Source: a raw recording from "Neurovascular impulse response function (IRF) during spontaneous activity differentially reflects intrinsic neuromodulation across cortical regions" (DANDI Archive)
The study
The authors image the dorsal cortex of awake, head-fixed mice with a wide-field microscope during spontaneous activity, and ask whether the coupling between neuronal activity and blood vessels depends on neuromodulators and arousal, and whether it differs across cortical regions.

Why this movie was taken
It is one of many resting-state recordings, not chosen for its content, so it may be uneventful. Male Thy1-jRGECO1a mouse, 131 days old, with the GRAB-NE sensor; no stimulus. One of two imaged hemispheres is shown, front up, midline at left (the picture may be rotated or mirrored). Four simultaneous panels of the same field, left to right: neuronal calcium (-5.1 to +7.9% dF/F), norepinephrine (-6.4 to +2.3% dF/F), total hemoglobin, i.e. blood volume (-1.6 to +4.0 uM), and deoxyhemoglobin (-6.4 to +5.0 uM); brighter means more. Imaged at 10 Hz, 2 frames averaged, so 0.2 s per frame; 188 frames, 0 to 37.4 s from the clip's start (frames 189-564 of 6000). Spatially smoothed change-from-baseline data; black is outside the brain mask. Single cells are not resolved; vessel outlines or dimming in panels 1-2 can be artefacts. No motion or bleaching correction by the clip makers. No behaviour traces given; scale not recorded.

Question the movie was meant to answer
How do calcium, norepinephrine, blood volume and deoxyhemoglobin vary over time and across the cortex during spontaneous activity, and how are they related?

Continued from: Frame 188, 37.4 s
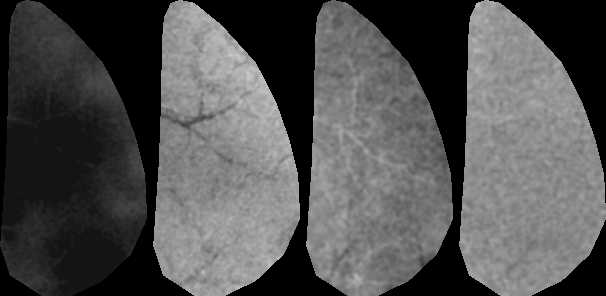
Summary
Excitatory neurons, local vessels and norepinephrine from locus coeruleus axons form a coupled system in this cortex. In other work, activity dilates arterioles and fresh inflow washes out deoxyhemoglobin, while norepinephrine can constrict vessels.

Neurons alternated between quiet, modest broad activations (such as 0.8, 8.8, 19.8 and 33.4 s) and regional bursts, at 4.2 to 4.4 s, 24.0 to 25.2 s and 26.0 to 28.4 s, centred beside and behind the central vein and largely sparing far-lateral cortex. The first two bursts were followed within about 0.5 to 1.5 s by filling of a fine, probably arterial mesh; the third only renewed filling already present, as blood moved into veins carrying oxygen-rich blood (29.6 to 30.2 s). Weaker responses followed some broad activations (1.5, 20.6, 34.4 s) but not that of 8.8 s. Blood volume and deoxyhemoglobin also swung hemisphere-wide, deoxyhemoglobin lagging and opposing volume by about 0.4 s. Neurons fell abruptly quiet for one frame at 12.2 s and in the last frame, 37.4 s.

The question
The movie answers this partly. Calcium varies most by region: bursts favour medial and central cortex (24.8, 28.0 s), while posterolateral cortex often stays active when medial and frontolateral cortex are silent (19.0, 35.6 s). Blood volume follows strong bursts locally (5.2, 25.4 s). Even in the first 23 s it weakly follows hemisphere calcium by 0.6 to 0.8 s (r = 0.38), deoxyhemoglobin does the opposite at 0.8 to 1.0 s (r = -0.55), and regional volume patterns best match calcium's about 0.8 s earlier. Much variation remains unexplained, and two other recordings, at least one from this mouse, showed little such volume lag. Deoxyhemoglobin changes mostly across the hemisphere and in veins, though it rises with volume at 10.4 to 10.8 s. GRAB-NE is comparatively uniform and opposes volume without leading it, as absorption would produce; in other work widefield GRAB-NE responses resembled GFP's [PMC12119086]. Rises near 3 and 28.4 s are the best candidates for real release. In another recording of this mouse GRAB-NE averaged over 1.5 s followed pupil size (r = 0.79), so slow changes may be real. Three bursts, no behaviour trace and probable movement cannot establish causes or true regional coupling differences.

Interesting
1. Medial and frontolateral neurons repeatedly fell silent while posterolateral neurons stayed active (2.4, 14.4, 19.0, 21.4, 30.4, 35.6 s). This could be a recurring network state. Confidence is moderate; clustering calcium maps across the full recording, with pupil and whisking traces, would test it.

2. At 25.2 s, arterial branches filled across quiet far-lateral cortex. Dilation may be conducted upstream to feeding arteries, as seen after sensory stimulation [PMC7481125], or a global drive may add to it. Confidence is low to moderate; two-photon diameter measurements along these branches, with focal optogenetic activation and disrupted endothelial conduction, could separate these.

3. The central vein briefly lost total hemoglobin just before or at the start of the first two bursts (3.6, 24.0 s), again at 24.8 s, and part of it at 26.6 s in the third. Large draining veins do this at locomotion onset in other mice [PMC11931294], so movement may accompany these bursts, although image shift contributes. Confidence is low to moderate; motion-corrected imaging with locomotion and intracranial pressure records would test it.

